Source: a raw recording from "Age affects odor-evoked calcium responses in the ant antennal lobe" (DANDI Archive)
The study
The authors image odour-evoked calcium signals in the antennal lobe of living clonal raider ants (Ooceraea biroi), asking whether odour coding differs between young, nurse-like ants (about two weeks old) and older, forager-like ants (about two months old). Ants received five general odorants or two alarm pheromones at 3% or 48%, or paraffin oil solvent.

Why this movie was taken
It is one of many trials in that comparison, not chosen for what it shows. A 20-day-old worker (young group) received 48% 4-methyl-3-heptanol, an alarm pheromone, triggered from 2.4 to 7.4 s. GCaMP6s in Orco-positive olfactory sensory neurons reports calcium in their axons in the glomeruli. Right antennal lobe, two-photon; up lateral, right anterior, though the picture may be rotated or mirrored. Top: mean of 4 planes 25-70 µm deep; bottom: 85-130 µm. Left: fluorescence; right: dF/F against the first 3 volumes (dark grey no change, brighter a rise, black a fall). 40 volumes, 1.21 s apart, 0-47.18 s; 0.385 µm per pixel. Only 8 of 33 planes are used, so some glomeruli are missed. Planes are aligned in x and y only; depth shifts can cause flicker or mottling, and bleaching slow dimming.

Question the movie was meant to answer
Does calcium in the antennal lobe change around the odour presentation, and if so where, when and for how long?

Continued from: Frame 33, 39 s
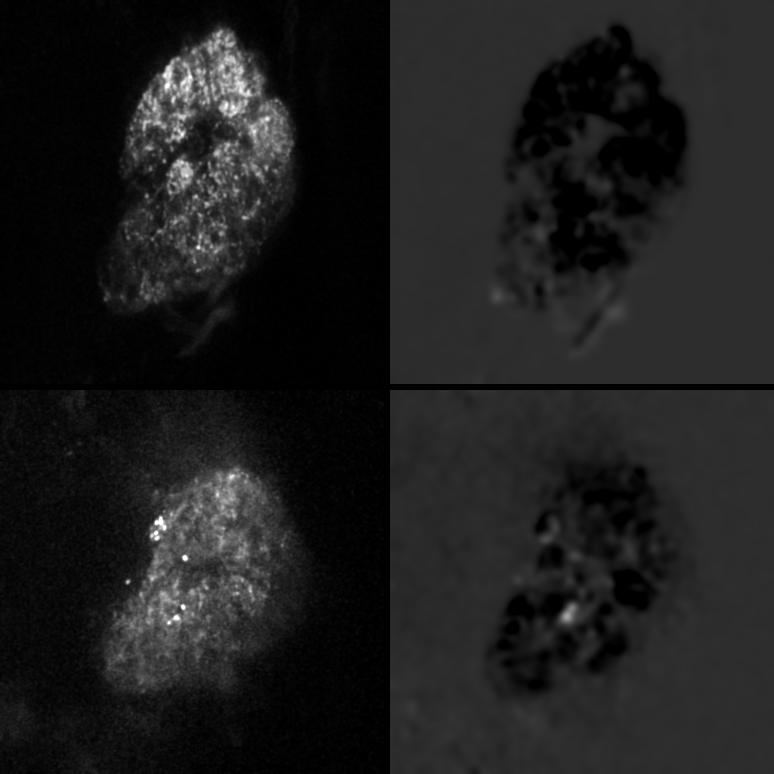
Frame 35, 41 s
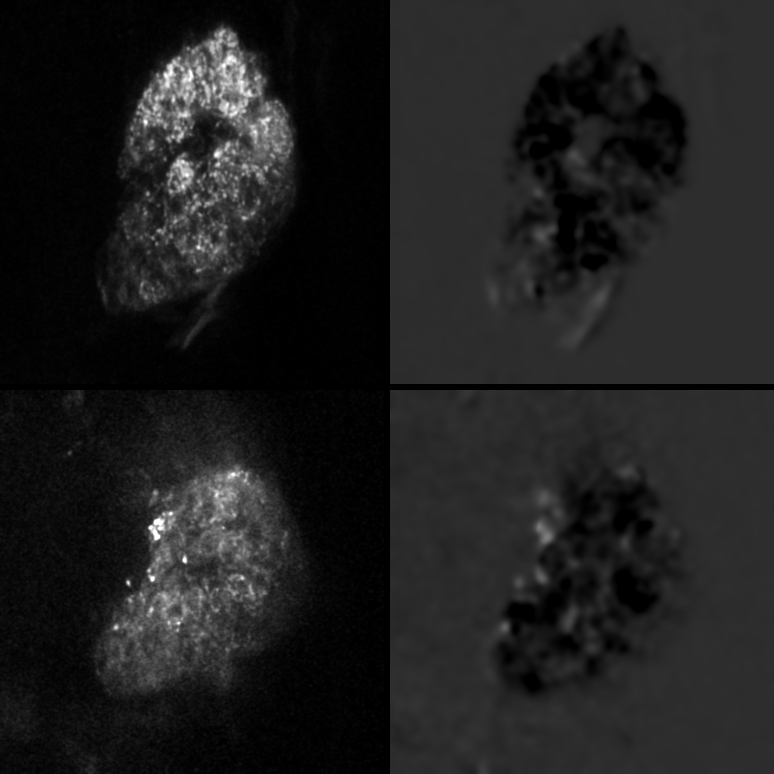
The sensory axons of the medial glomerulus remain near rest, and no glomerulus shows a convincing new response, over 30 s after the odour ended. Much of the shallow lobe's darkening lifts at 40 s, far too broadly to suggest release from inhibition in selected glomeruli; the brain is still moving, and the medial strand changes from a dark to a bright edge by 41 s.

In the deep planes, the central granules and their dF/F rise fade as the granules along the posterior edge brighten. This exchange suggests that the tissue tilted or shifted in depth, and it supports reading the central rise as refocused structure rather than firing. The spot at the posterior-medial corner thins to a streak but is still about 65% above baseline. The same corner also brightens in this ant's other trials, including one with ethylpyrazine, so a slow shift of the lobe's edge explains it better than axons driven by the pheromone.

The dark anterior deep glomerulus shows its ring of terminals again at 41 s, yet stays dark. Simple loss of focus therefore explains it less well; bleaching, lower resting calcium or a different cut through it remain possible.

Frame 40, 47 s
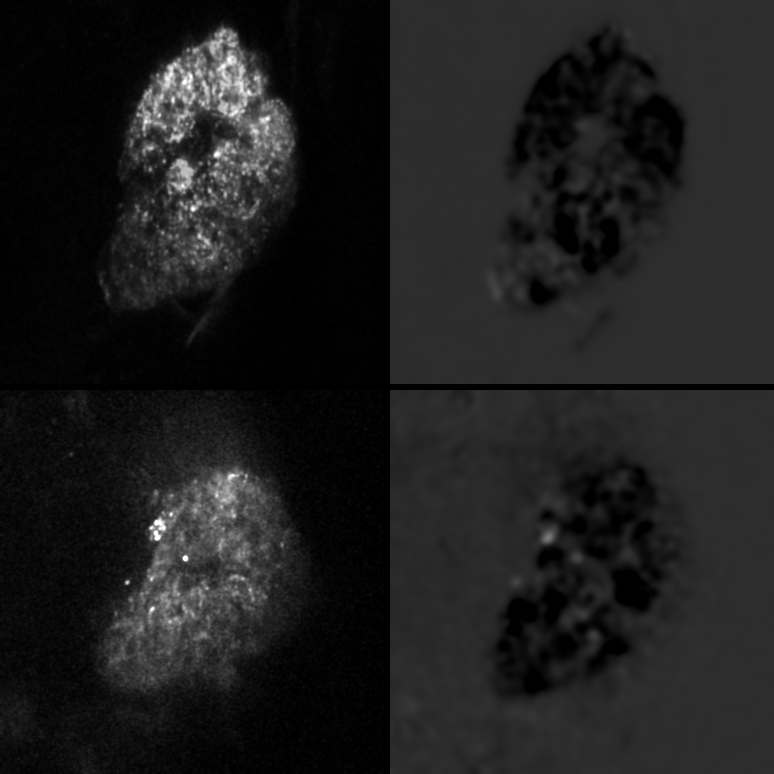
The sensory axons of the medial glomerulus end the recording near rest, and no glomerulus shows a convincing new response. The strongest check is at 47 s: the medial strand almost vanishes from dF/F, so that edge is close to its starting position, yet no compact patch returns. The most plausible odour-linked event is therefore this one glomerulus, raised from about 10 s to just past 30 s, then cleared as firing slowed. Another trial of this ant with the same pheromone shows the same glomerulus rising at the same time and fading by about 30 s, while ethylpyrazine raises other glomeruli instead. That makes an odour response likely, although no solvent trial was compared.

The neighbouring posterior patch is dark again from 44 to 47 s, whether the strand is bright or nearly flat. Strand movement alone explains this poorly, but the same patch ends 30-45% low in this ant's other trials too. The pheromone is therefore not needed; high activity during the short baseline, bleaching or depth drift could each contribute.

Anterior glomeruli at both depths stay dark as the strand shifts and settles, while posterior deep granules weaken at 47 s. Bleaching plus lasting depth drift could account for this, and inhibition cannot be inferred.

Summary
Olfactory sensory neurons carry odour information from the antenna into the lobe's glomeruli. Odour opens their receptor-Orco channels, and spikes then admit calcium into the axon terminals, which GCaMP6s reports. The axons showed no convincing response up to 2 s. At 4-5 s a posterior-medial cluster brightened by 30-40%, but it fell below baseline by 6 s while odour was still on; it swings similarly before odour in other trials of this ant, so it is probably not a response. A neighbouring medial glomerulus rose at 10 s, 7 s after the trigger and 2 s after odour offset, and was brightest, about 80% above baseline, at 13-15 s. It was still about 35% raised at 30 s at shallow depth; its deep counterpart reached about 45% and was mostly gone by 27 s. By 33-35 s only a remnant remained, and at 47 s no compact patch returned, even with the medial strand nearly in place. Slowing input followed by calcium clearance probably explains this decline. Repeated movement, clearest at 12, 22-24, 34 and 39 s, blurs its timing. The lobe darkened by about 20%, which fits bleaching and depth drift better than general inhibition.

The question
Largely answered for one glomerulus. Calcium rose in one medial glomerulus from 10 s to just past 30 s, starting after the 2.4-7.4 s trigger. Within this movie, the best evidence is the compact patch at 10-15, 18 and 27 s, seen while the medial strand was mostly at or near its starting position, and its absence at 47 s. Beyond it, a second trial of this ant with the same pheromone shows the same glomerulus rising at the same time, also at both depths, whereas ethylpyrazine raises different glomeruli. The pheromone is therefore the likely cause. No lobe-wide activation appeared. Movement, unsampled planes and the lack of a solvent comparison still limit the claim.

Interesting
1. The medial glomerulus responded late and for long. Because the delay repeats with the same pheromone, spontaneous firing is unlikely. Other ants given this pheromone begin to respond at about 6 s and ethylpyrazine responses in this ant at 7-8 s, so slow vapour delivery probably explains part of the delay, and lingering vapour or continued firing after a strong pulse the long plateau. In flies, strong odour pulses also leave sensory neurons firing after offset (PMC4994068). Vapour measured at the antenna and solvent trials would separate these. Confidence in the odour response is fairly high.

2. The second trial with the same pheromone also raised an anterolateral deep glomerulus from about 5 s, during the odour, but that place stayed nearly flat here. Either its axons responded in only one trial, or the sampled planes missed it. Confidence is low; denser depth sampling and more repeats would tell.

3. The posterior-medial cluster and an anterior shallow glomerulus ended well below baseline, but both also darken in this ant's ethylpyrazine trial. Suppression by the pheromone is therefore not needed; bleaching, depth drift or, for the cluster, high activity during the short baseline could explain it. A longer baseline, three-dimensional registration with a calcium-insensitive reference and solvent trials would test this.

